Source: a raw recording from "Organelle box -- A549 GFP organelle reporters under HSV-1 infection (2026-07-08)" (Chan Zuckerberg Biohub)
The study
Live human A549 lung adenocarcinoma cells, each well carrying one GFP-tagged organelle marker, are left uninfected or infected with mCherry-tagged herpes simplex virus 1 at MOI 3 and imaged on a spinning-disk confocal. With this marker there are 18 uninfected fields (wells A2, D2) and 32 infected fields (B2, C2).

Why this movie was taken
It is one uninfected control field, for comparison with infected fields shown at the same fixed contrast; it was not chosen for any event. Top left: TOMM20-GFP (mitochondrial outer membrane), a maximum projection that may not span the whole cell depth. Top right: label-free phase, one plane. Bottom left: the virus's mCherry channel, one plane; no virus was added here. Bottom right: Hoechst (DNA), one plane. Seven frames, at 0, 3, 6, 9, 12, 15 and 18 h after virus was added to the infected wells; 0.351 µm per pixel. Fluorescence is shown with gamma 0.7 and bright parts can saturate. Bleaching, drift and focus are uncorrected. Cells can move, divide or detach unseen between frames, and fields of one well may overlap.

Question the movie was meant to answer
What do mitochondria, nuclei and cell shape and number look like over 18 h without infection, and does anything change?

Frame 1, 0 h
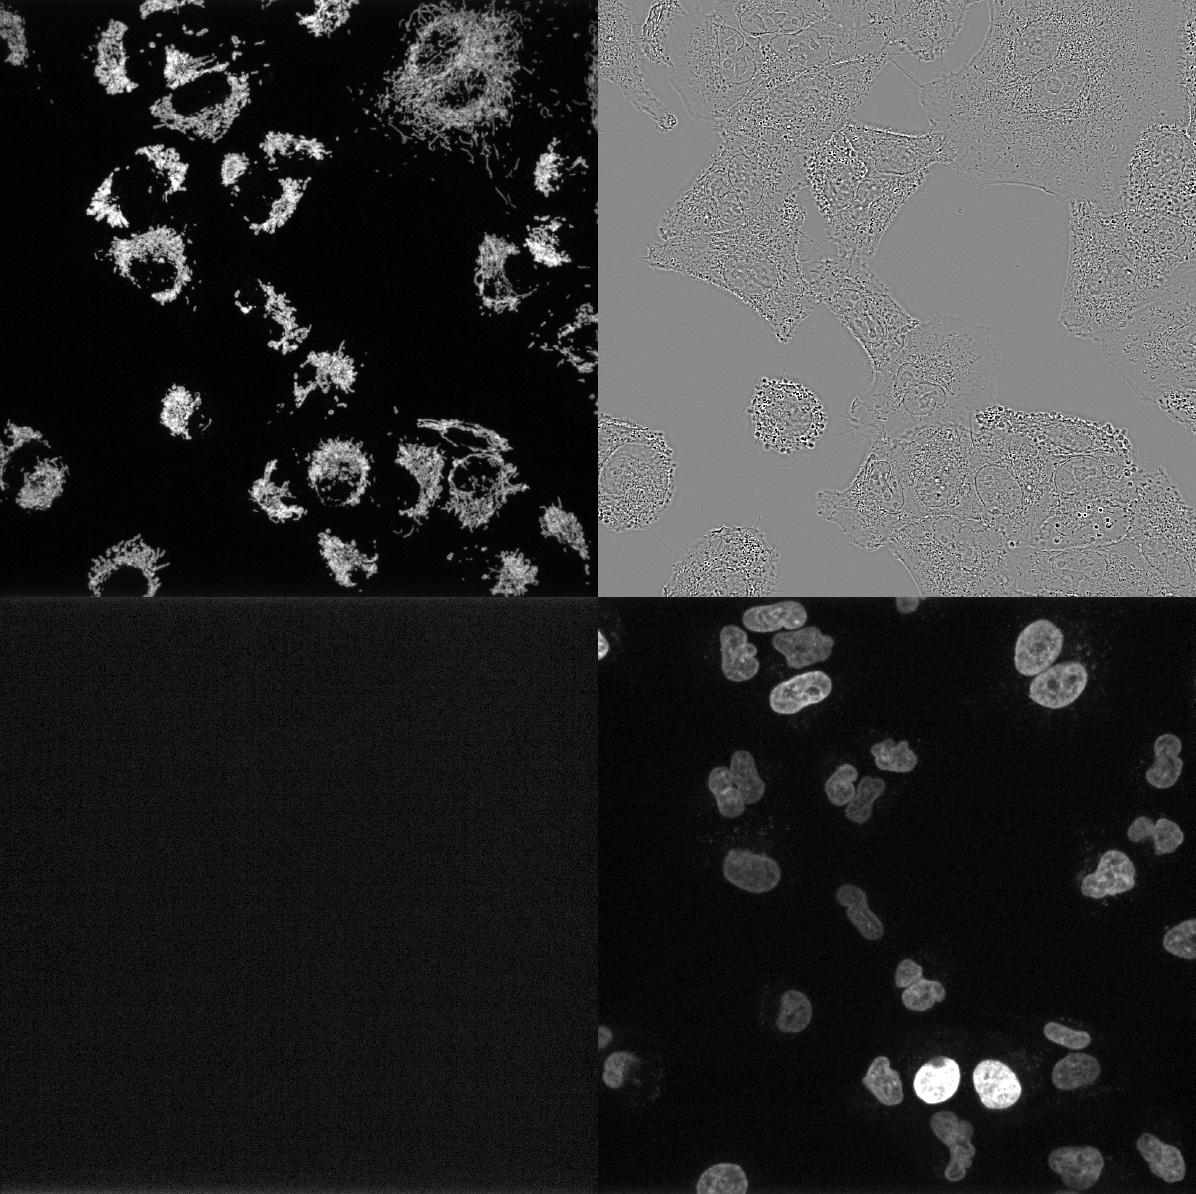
These A549 cells are a flat epithelial carcinoma line whose mitochondria form a moving network, continually remodelled by fusion and fission and carried along microtubules. TOMM20, an import receptor in the outer membrane, outlines that network. The field sets the uninfected baseline: how much mitochondria, nuclei and cell number change from growth, migration and imaging alone, so that changes in infected wells can be attributed to HSV-1.

At 0 h the cells are attached and spread in islands with open substrate between them, so they have room to move and divide. In most, mitochondria crowd around or to one side of the nucleus as short, densely packed tubules, leaving the thin cell margins nearly empty. One very large, flat cell instead carries long filaments radiating around two adjacent nuclei and is probably binucleate. Mitochondrial form therefore already varies from cell to cell without virus, and perinuclear clustering alone cannot be read as infection.

Many nuclei are lobed or indented, and none shows clear mitotic chromosomes. Two neighbouring nuclei stain far more strongly with Hoechst; higher DNA content is possible, but so is weaker dye efflux, since A549 cells are known to export Hoechst through ABCG2. One isolated cell is compact and rimmed with granules or vesicles, perhaps poorly spread or stressed. The mCherry channel shows only background, as expected without virus.

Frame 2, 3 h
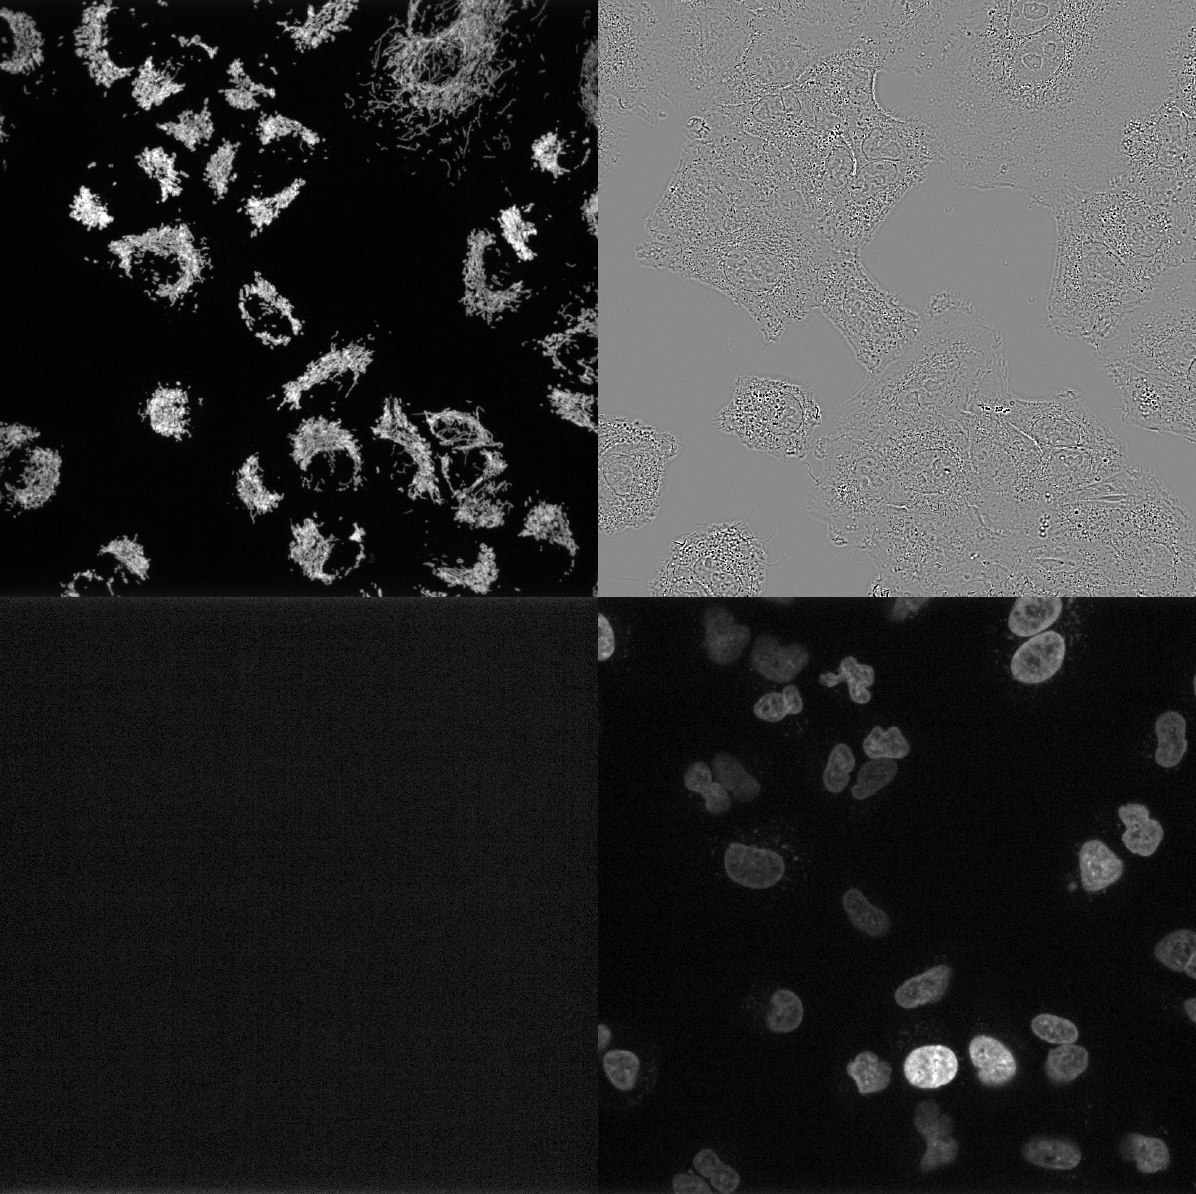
The uninfected cells are spreading and shifting, and two have probably divided since 0 h. In the upper island, the largest and brightest nucleus, with one mitochondrial crescent beneath it, has given way to two smaller lobed nuclei with a mitochondrial cluster each, lying within the same wedge of cytoplasm. Near the lower edge, a single smooth oval nucleus capped by one mitochondrial arc has become two nuclei, one of them bilobed, and the arc two clusters. A neighbour's arrival is possible in either place but fits the divided mitochondria less well. No mitotic chromosomes are visible, so both divisions fell between frames.

The isolated granular cell now has an angular, thinner edge, which favours incomplete spreading over the lasting stress I suggested. The lower island has also pushed its margins outward.

In the middle of the field, one cell's mitochondria have gone from a one-sided cluster to a ring around the nucleus, while its neighbour's compact cluster has stretched into a band. Both networks remain tubular, so this looks like transport along a rearranging cytoskeleton rather than fragmentation. One of the two strongly Hoechst-stained nuclei has dimmed more than the other, so their brightness is not a stable measure of DNA content.

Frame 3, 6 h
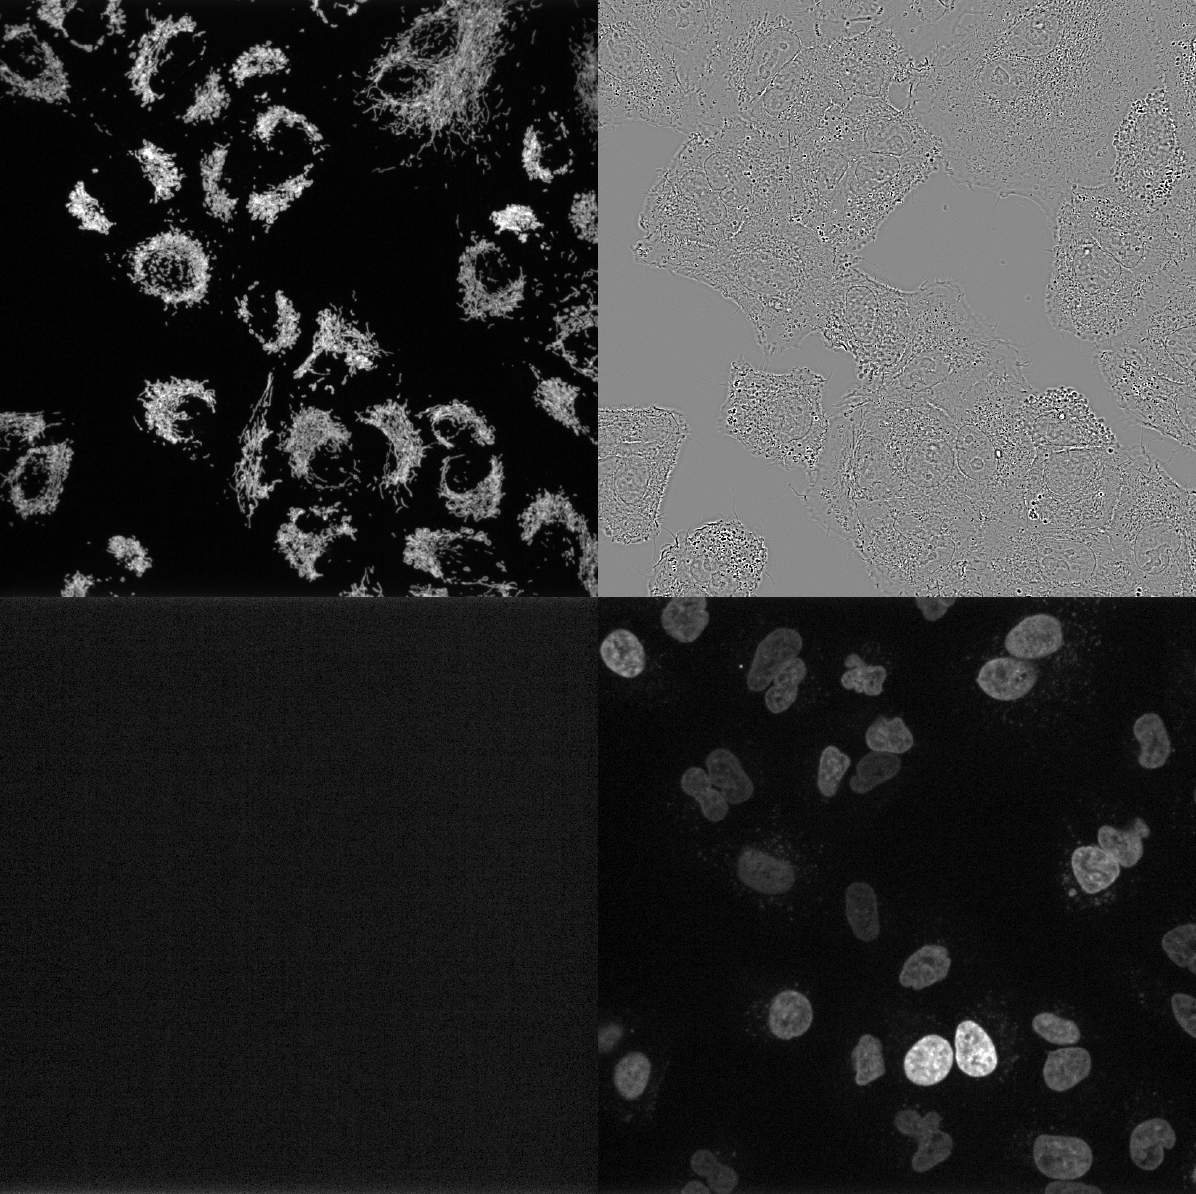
The uninfected cells keep spreading and migrating, and each redistributes its mitochondria without losing the tubular network. The isolated granular cell is now polygonal, its compact mitochondrial cluster opened into a crescent around the nucleus, which further supports delayed spreading. At the free edge of the lower island, another cluster has drawn out into long, parallel filaments, probably along microtubules aligned with an elongating cell.

These arrangements are reversible: the mid-field band described at 3 h is now a fan, and its nucleus is rounder. Some cells also look more vesicle-rich in phase, so granularity alone would not mark infection.

In the large cell, both nuclei have shifted but remain together within one mitochondrial network, supporting binucleation. The pair near the lower edge is different: its two nuclei persist with separate mitochondrial clusters, which supports division before 3 h, and the nearer nucleus is still bilobed. The two probable daughters in the upper island also keep their own clusters. The dimmed Hoechst-bright nucleus has brightened again, so focus or dye exchange is more plausible than changing DNA content. No mitotic chromosomes are visible.

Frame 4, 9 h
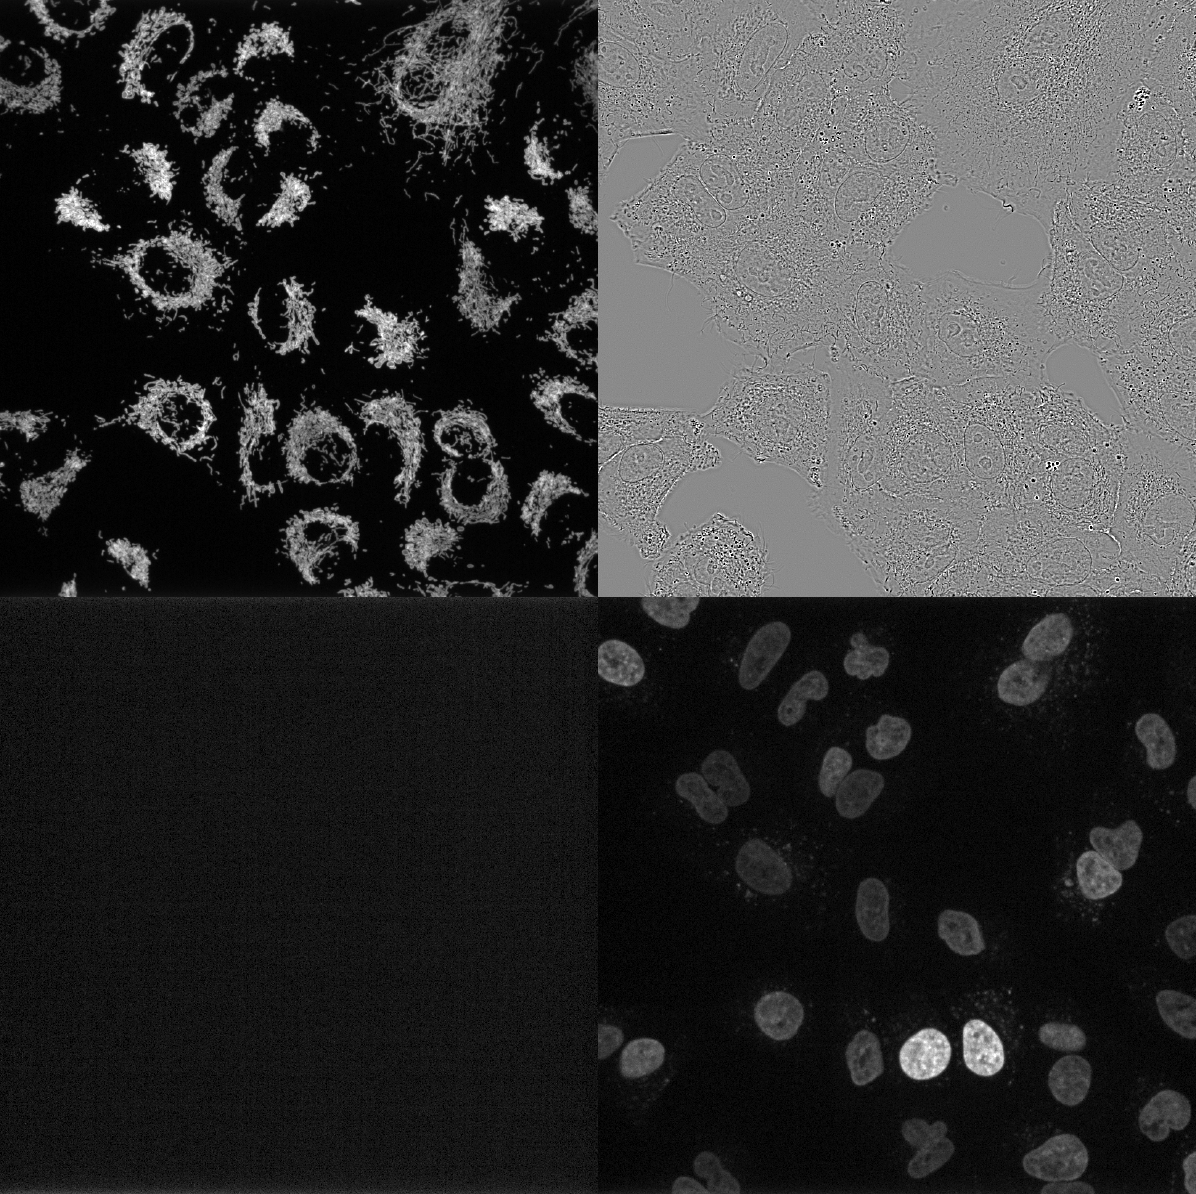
The uninfected cells are closing the gaps in the sheet by spreading and migrating, not by multiplying. The formerly isolated granular cell now touches its lower-left neighbour, and the central and right-hand islands have joined across part of the gap, leaving two smaller spaces. Interior nuclei have not visibly increased in number, and none shows mitotic chromosomes.

Mitochondria follow these shape changes. In the newly joined granular cell, the crescent has become a ring with a tail of tubules pointing toward the new contact. A cell bordering the central gap has done the reverse: its ring has been drawn into a band on the gap side of the nucleus, probably as the cell elongated along that edge. The long parallel filaments in the lower island have shortened into a blockier network but remain tubular.

Two overlapping nuclei in the upper island have separated, as expected when neighbouring cells slide apart. The vesicle-rich cell at upper right now looks flatter and less granular, so that state can also be reversible without virus.

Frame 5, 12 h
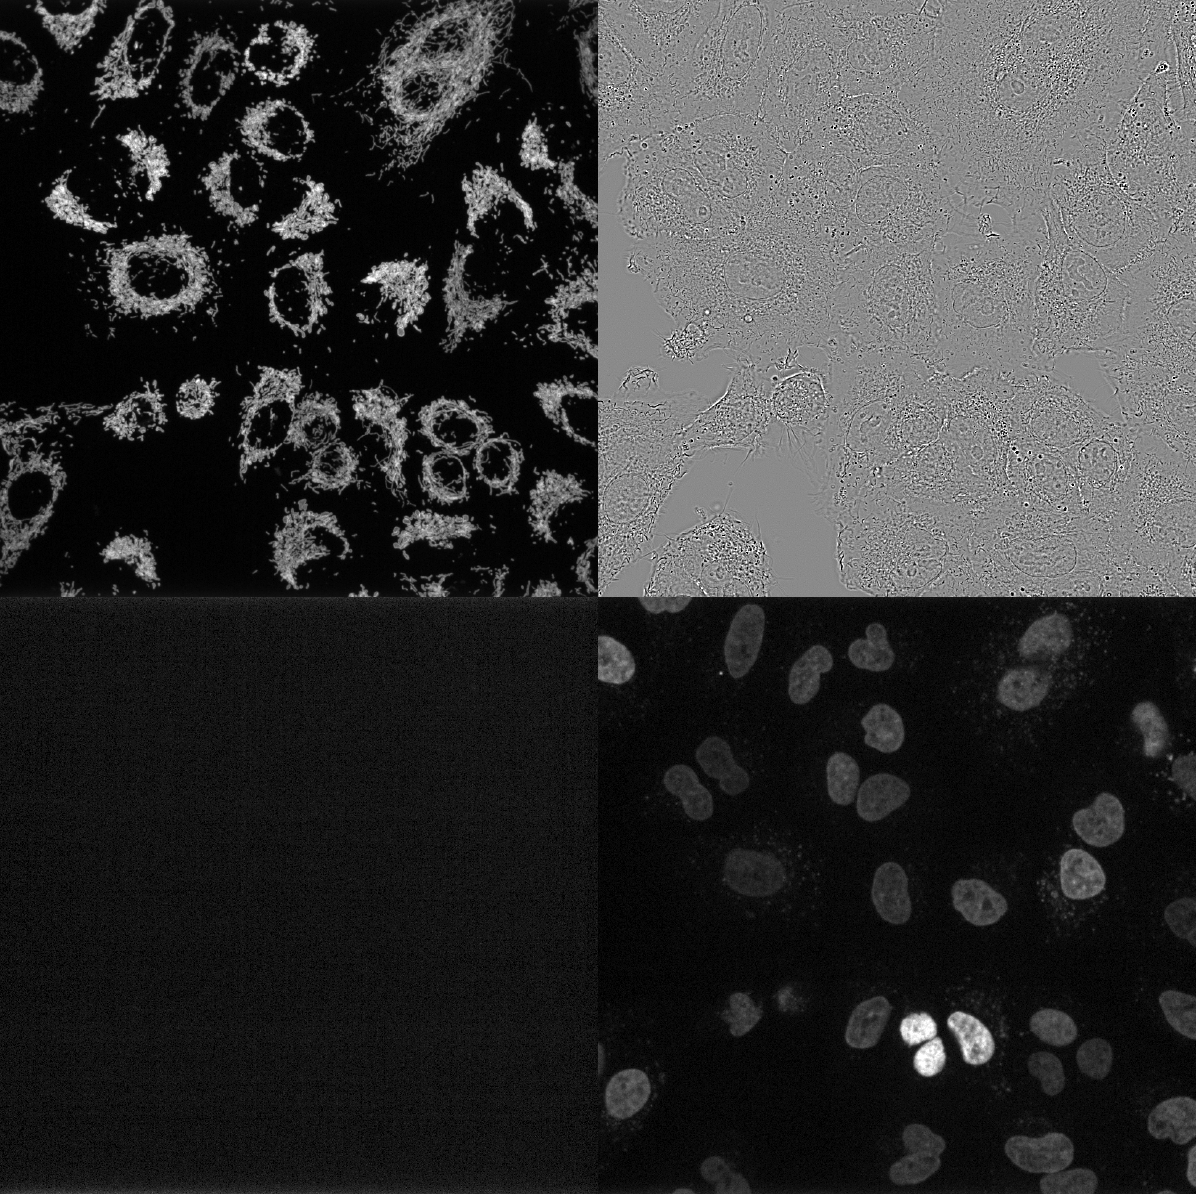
The uninfected cells are multiplying again as well as spreading: three probably divided between frames. The formerly isolated granular cell has given way to two small cells, one still rounded with fine fibres toward the substrate, so it probably divided recently; this argues against lasting stress. In the lower island, one strongly Hoechst-stained nucleus became two small, equally bright nuclei, and a nucleus to its right also became two. Mitosis itself went unseen.

Each new nucleus has its own mitochondrial cluster or ring, as expected when the network is partitioned at cytokinesis. Daughters in the island already show tubules, while the recent pair's mitochondria look shorter. In other cells Drp1-driven fission precedes division, but rounding alone could also compact them.

The bright nucleus passed its brightness to both daughters, so weak dye efflux or high DNA content did not stop it cycling. The central gap has closed to a remnant, while a smaller one to its lower right stays open. At the left edge, one cell has extended long mitochondrial filaments toward the new pair, and its neighbour's compact cluster has opened into a ring.

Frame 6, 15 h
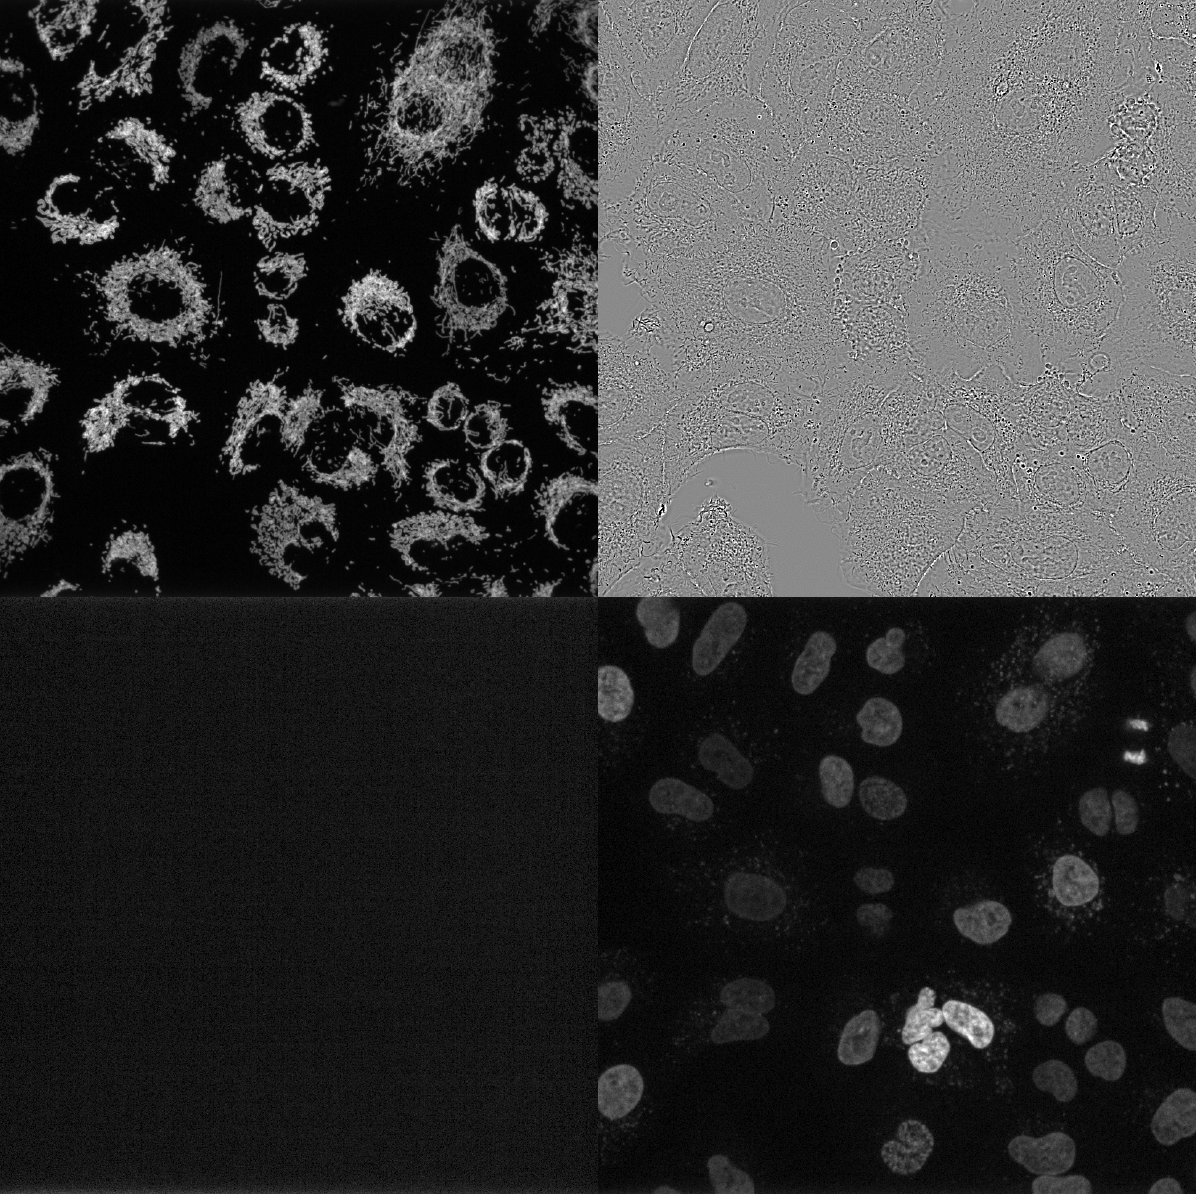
The uninfected culture is cycling briskly, and mitosis is directly visible for the first time. Near the large binucleate cell, one cell has rounded and pinched into two granular halves. Its condensed chromosomes lie in two parallel plates, so it is in late anaphase or telophase. Its mitochondria are dots and short rods, unlike the tubules of its interphase neighbours; they surround both plates, so both daughters inherit a share, and some still lie across the waist. This matches other dividing cells, where DRP1-driven fission breaks up the network in mitosis and fusion rebuilds it afterwards (PMC8595210).

Since 12 h, two other single nuclei have each become a small pair with separate mitochondrial clusters, so those cells probably divided unseen. A third pair, nuclei pressed together within a shared mitochondrial rim, may be new daughters or a binucleate cell. At the bottom of the lower island, a notched nucleus has coarse, speckled chromatin and an intact outline, suggesting prophase.

The pair of daughters seen at 12 h has flattened, with tubules spread around both nuclei, so post-mitotic compaction reverses within 3 h. Rounding, compact mitochondria and brief fragmentation therefore also arise without virus.

